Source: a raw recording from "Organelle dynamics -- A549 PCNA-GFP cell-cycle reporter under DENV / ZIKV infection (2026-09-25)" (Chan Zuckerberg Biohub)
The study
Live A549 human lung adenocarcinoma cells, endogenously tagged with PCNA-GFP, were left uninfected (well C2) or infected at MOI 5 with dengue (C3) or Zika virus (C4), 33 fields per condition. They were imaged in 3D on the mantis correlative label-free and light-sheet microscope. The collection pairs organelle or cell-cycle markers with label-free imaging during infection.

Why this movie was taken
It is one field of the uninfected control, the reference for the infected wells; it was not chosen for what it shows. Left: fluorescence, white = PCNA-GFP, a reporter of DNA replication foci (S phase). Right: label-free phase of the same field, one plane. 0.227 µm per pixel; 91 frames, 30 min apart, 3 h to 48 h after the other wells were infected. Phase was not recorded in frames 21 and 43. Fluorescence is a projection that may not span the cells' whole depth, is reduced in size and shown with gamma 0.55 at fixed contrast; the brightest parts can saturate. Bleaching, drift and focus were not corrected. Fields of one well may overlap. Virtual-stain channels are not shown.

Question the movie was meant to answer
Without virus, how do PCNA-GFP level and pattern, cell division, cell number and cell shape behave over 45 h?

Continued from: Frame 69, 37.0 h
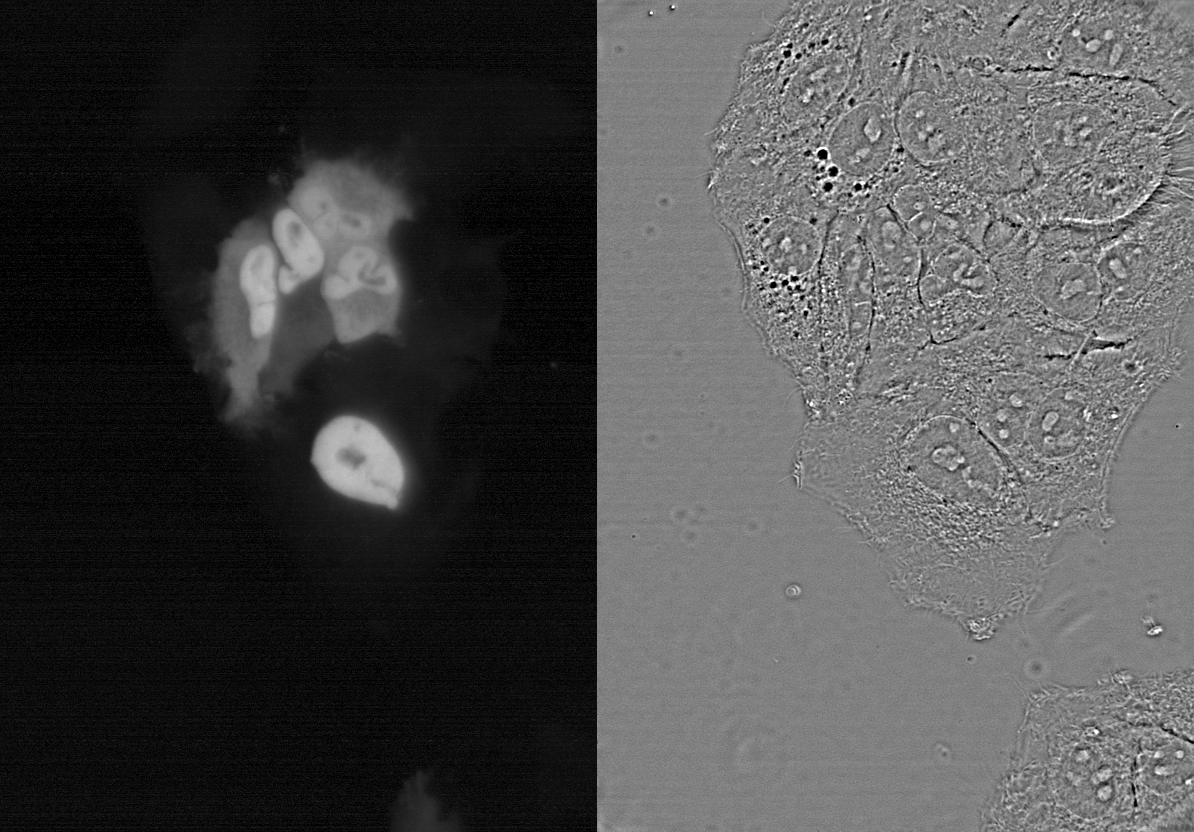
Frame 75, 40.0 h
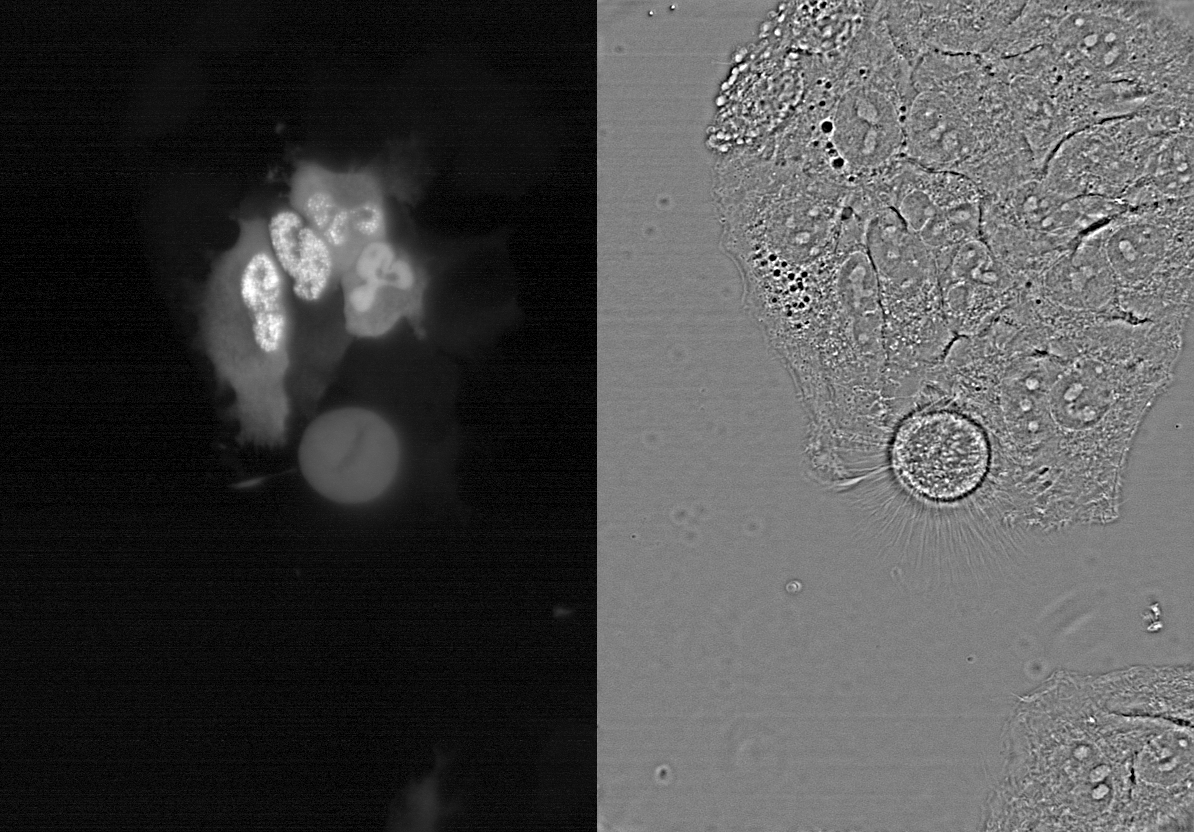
The lower cell has entered mitosis, so its long G2, about 6 h after the last foci faded, was a delay rather than an arrest. Its PCNA turned mottled and its nucleolus blurred at 39.5 h, probably as chromosomes condensed; by 40.0 h it is a sphere on retraction fibres, PCNA fills it after envelope breakdown, and an oblique dark bar suggests a metaphase plate.

The older granddaughters entered S phase about an hour apart, with foci by 37.5 h and 38.5 h, giving G1s of roughly 9.5 and 10.5 h. In the younger pair, the fainter, multilobed nucleus gained foci by 40.0 h, so weak PCNA accumulation did not block replication; its folded sister remains focus-free.

GFP-poor cells divided in quick succession. The cell contracted at 37.0 h had left two nuclei with small, fresh nucleoli by 38.0 h; its upper neighbour then rounded at 38.0 h and was split by 38.5 h. A marginal cell rounded at 38.5 h, was two spheres by 39.0 h and is now respreading with beaded edges.

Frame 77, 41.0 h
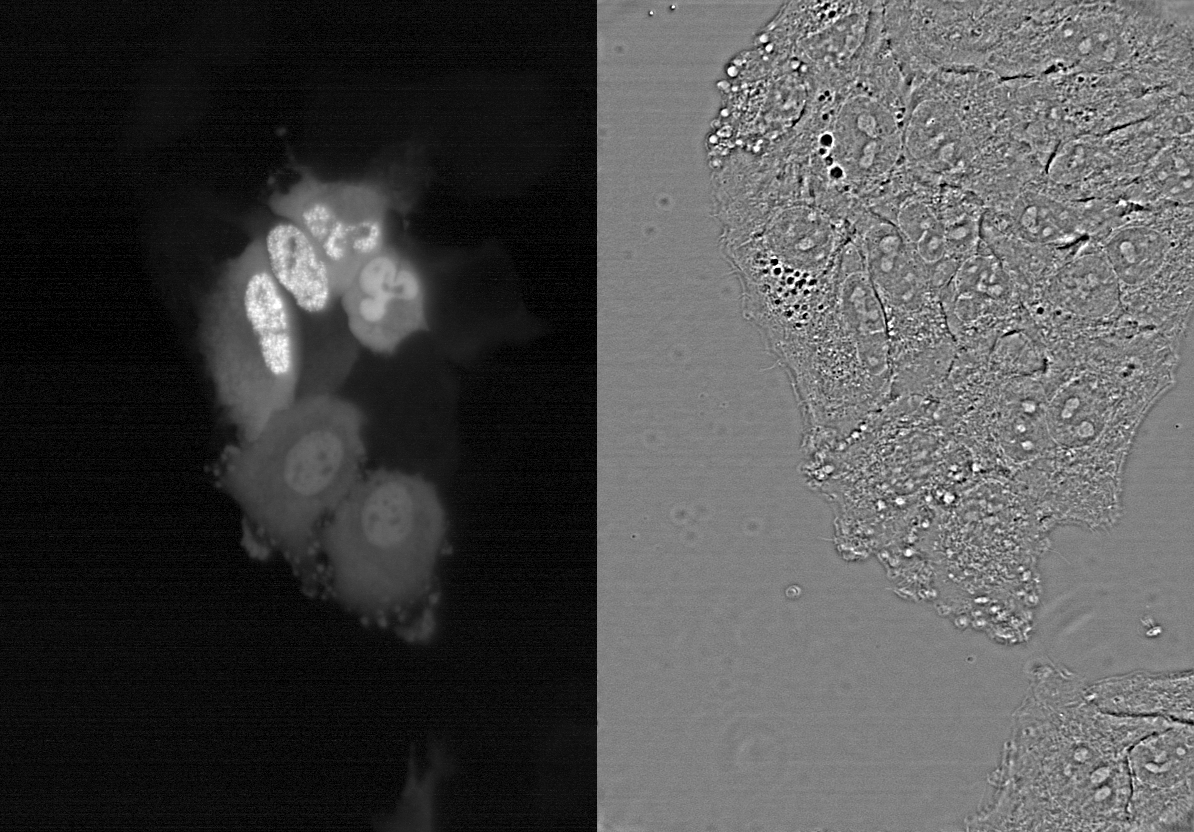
The lower cell has completed mitosis, and its two daughters are already rebuilding nuclei. The metaphase sphere at 40.0 h had become two flattening cells by 40.5 h, supporting the dark bar as its chromosome plate. By 41.0 h PCNA modestly exceeds cytoplasmic level in both nuclei, so envelopes have re-formed and import has begun. This is quicker than in the younger granddaughter pair, though thinner cytoplasm may make it easier to see. The several small dark gaps are probably nucleoli reassembling at separate sites. Both nuclei are smooth ovals, so lobing is not a general result of division here and may be particular to the other PCNA-GFP lineage.

The daughters respread past the old margin with beaded edges, where retraction fibres may have preserved adhesion sites.

Both older granddaughters remain in S phase, and the multilobed nucleus has brighter foci, confirming its entry. Its folded sister is still focus-free about 11.5 h after division. The recently divided marginal cell is flattening again.

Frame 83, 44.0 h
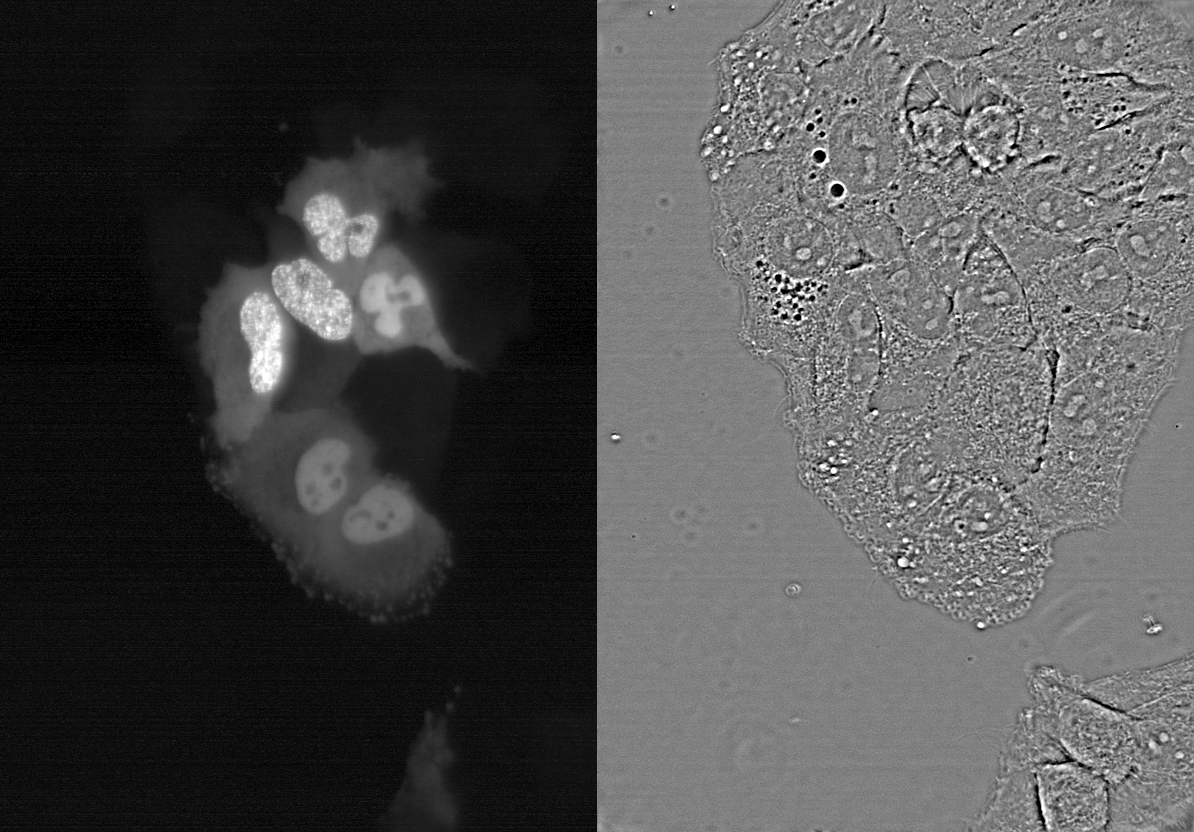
Two GFP-poor cells have gone through mitosis while the PCNA-GFP lineages advance more slowly. In the upper sheet, one cell became smooth-edged by 43.0 h, was a sphere at 43.5 h and is now two bodies, with retraction fibres spanning the space it vacated. A cell in the neighbouring island was also round at 43.5 h and is now probably a flattening pair. Closer to the lower cell's daughters, another GFP-poor cell has gained a sharp border and lost clear nucleoli, possibly early mitosis.

The lower cell's daughters are in early G1: PCNA import continues without foci and nucleoli are fewer and clearer. Their free edges are still studded with small blebs 3.5 h after division, longer than the roughly 2 h the upper cell's daughters needed, so cortical calming after mitosis varies. Both nuclei have become slightly indented, so some nuclear deformation is not confined to the other lineage.

Both older granddaughters keep many foci, about 5.5 and 6.5 h into S phase. The multilobed nucleus is swelling as it replicates, probably through import. Its folded sister, which has extended a tapered process, remains focus-free 14.5 h after division, consistent with prolonged G1 or arrest.

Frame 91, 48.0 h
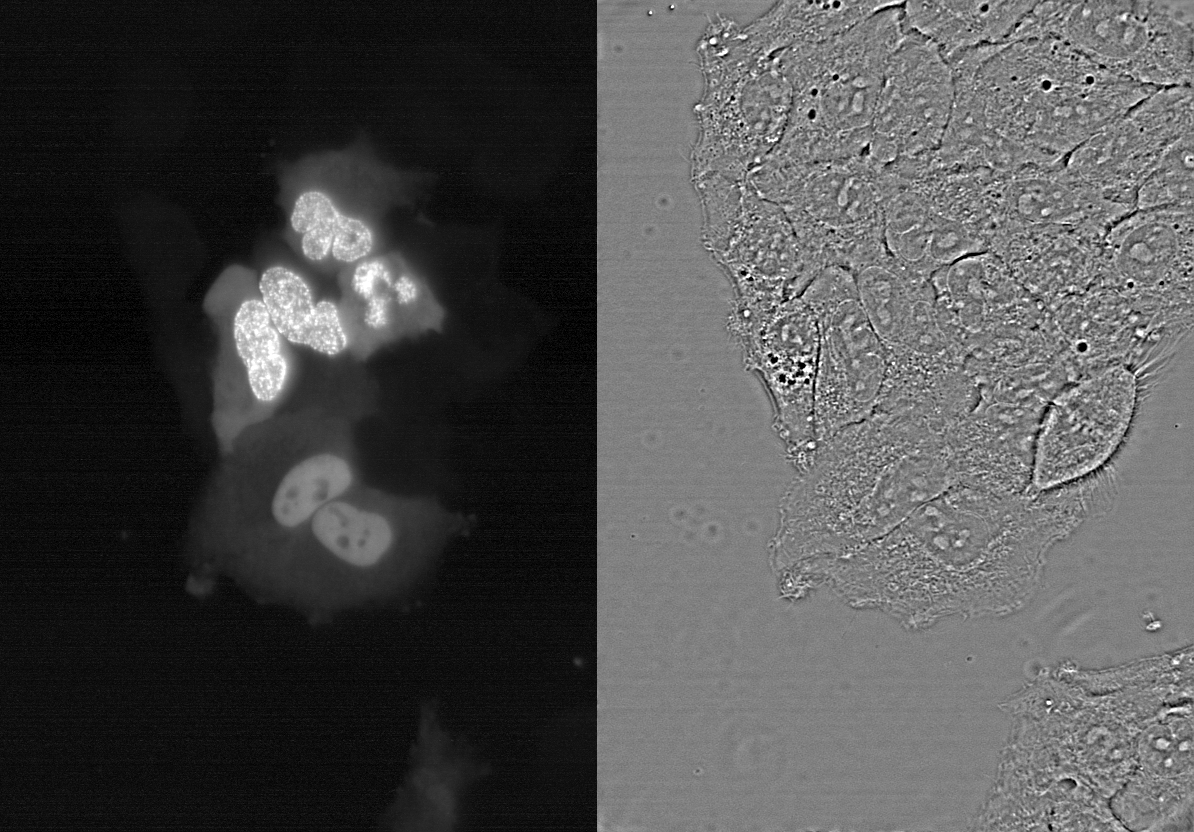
The folded granddaughter has entered S phase, so the arrest I left open at 44.0 h is ruled out. Its PCNA was still even at 46.5 h but gathered into bright foci by 47.0 h, giving a G1 of about 17.5 h against about 10.5 h for its sister. Sisters can therefore diverge widely without virus. All its separated-looking nuclear parts gained foci together, suggesting they share one replication programme.

The multilobed sister and both older granddaughters are still replicating, with foci along their nuclear rims, consistent with mid S. The lower cell's daughters remain focus-free in G1, 7.5 h after division; their nuclei have enlarged against dimmer cytoplasm, as import and spreading would produce. Their blebs were gone by 45.0 h, and swollen lobes recurred at their margin.

GFP-poor cells divide in a cluster. The suspected mitotic cell was a sphere at 44.5 h and two bodies at 45.0 h. A broad cell near the margin drew in on long retraction fibres at 45.0 h and was two cells by 46.5 h, each holding one of its large droplets. A droplet-rich marginal cell was a sphere at 46.0 h and a pair by 46.5 h; another rounded at 47.0 h and had split by 47.5 h. One more now draws in, probably in mitosis, so proliferation continues as the sheet crowds.

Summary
PCNA clamps load at DNA replication sites, disperse when copying ends, and spread through the cell when the nuclear envelope breaks down, so PCNA-GFP lets each marked cell be staged. Two marked cells became six. The upper cell finished S phase by 3.5 h and divided at about 5.5 h. Its daughters spent 6 to 7 h in G1, entered S phase at about 12 to 12.5 h, moved from fine foci to large late clusters (24.5 h), finished after 13 and 15 h of replication, and divided at about 28 and 29.5 h after a G2 of about 2 h. The four granddaughters entered S phase between 37.5 and 47.0 h. The lower cell cycled more slowly: at least 12 h in G1, about 17.5 h in S phase, about 6 h in G2, and division at 40.5 h. At least a dozen GFP-poor divisions were also seen, several with incomplete rounding. Meanwhile the sheet closed a gap by about 16 h, explored its free edge with ruffles or blebs, and became more crowded.

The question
The movie answers this partly. It is clear for PCNA pattern and division: foci mark S phase (3.0, 24.5, 48.0 h), even nuclear PCNA marks G1 or G2 (13.5, 37.0 h), and PCNA fills mitotic cells (27.5, 29.0, 40.0 h). Nuclear PCNA is low after division, then recovers. Cell number rises, with about six GFP-poor divisions between 44.0 and 47.5 h alone, and no death was evident, but the island runs out of the field, so there is no full count. Cells are mostly flat, draw in for mitosis within about an hour, and become more tightly packed by 48.0 h. Absolute PCNA level is not answered, given bleaching, saturation, changing focus and one dimmer frame (37.5 h). Only two marked founders were followed through division, so normal timing needs the other fields.

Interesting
1. Nuclei of the upper lineage were lobed after both divisions, while the lower cell's daughters were only slightly indented. Another uninfected field of this well also shows lobed nuclei, so the trait is probably not unique to this family. It could reflect inherited segregation errors, a lamina defect or squeezing. I am confident of the shapes, not the cause. Imaging chromatin and lamin in 3D through mitosis, at low and high density, would separate these.

2. Timing is slow and variable. S phase took 13 to 17.5 h, against about 7 h in a HeLa reporter line whose G2 of about 2 h resembles most cells here (PMC3447815). G1 lengthened from 6 to 7 h in the daughters to about 9.5 to 17.5 h in the granddaughters, and one sister pair diverged by about 7 h. In RPE1 cells sister G1 lengths are correlated, and variation in them depends on p53 (PMC5364389). Crowding, inherited DNA damage or light exposure could contribute, but the lower founder's G1 of at least 12 h began before the island filled. The timings are fairly secure; the trend rests on one family. A CDK2 sensor, p53 and 53BP1 readouts, varied light dose and plating density would test it.

3. The younger granddaughters accumulated nuclear PCNA slowly, yet both replicated. Weak import, a leaky envelope or overlying cytoplasm could explain it; I am moderately sure of the delay. An NLS reporter, photobleaching recovery and depth-resolved nuclear-to-cytoplasmic ratios would distinguish them.

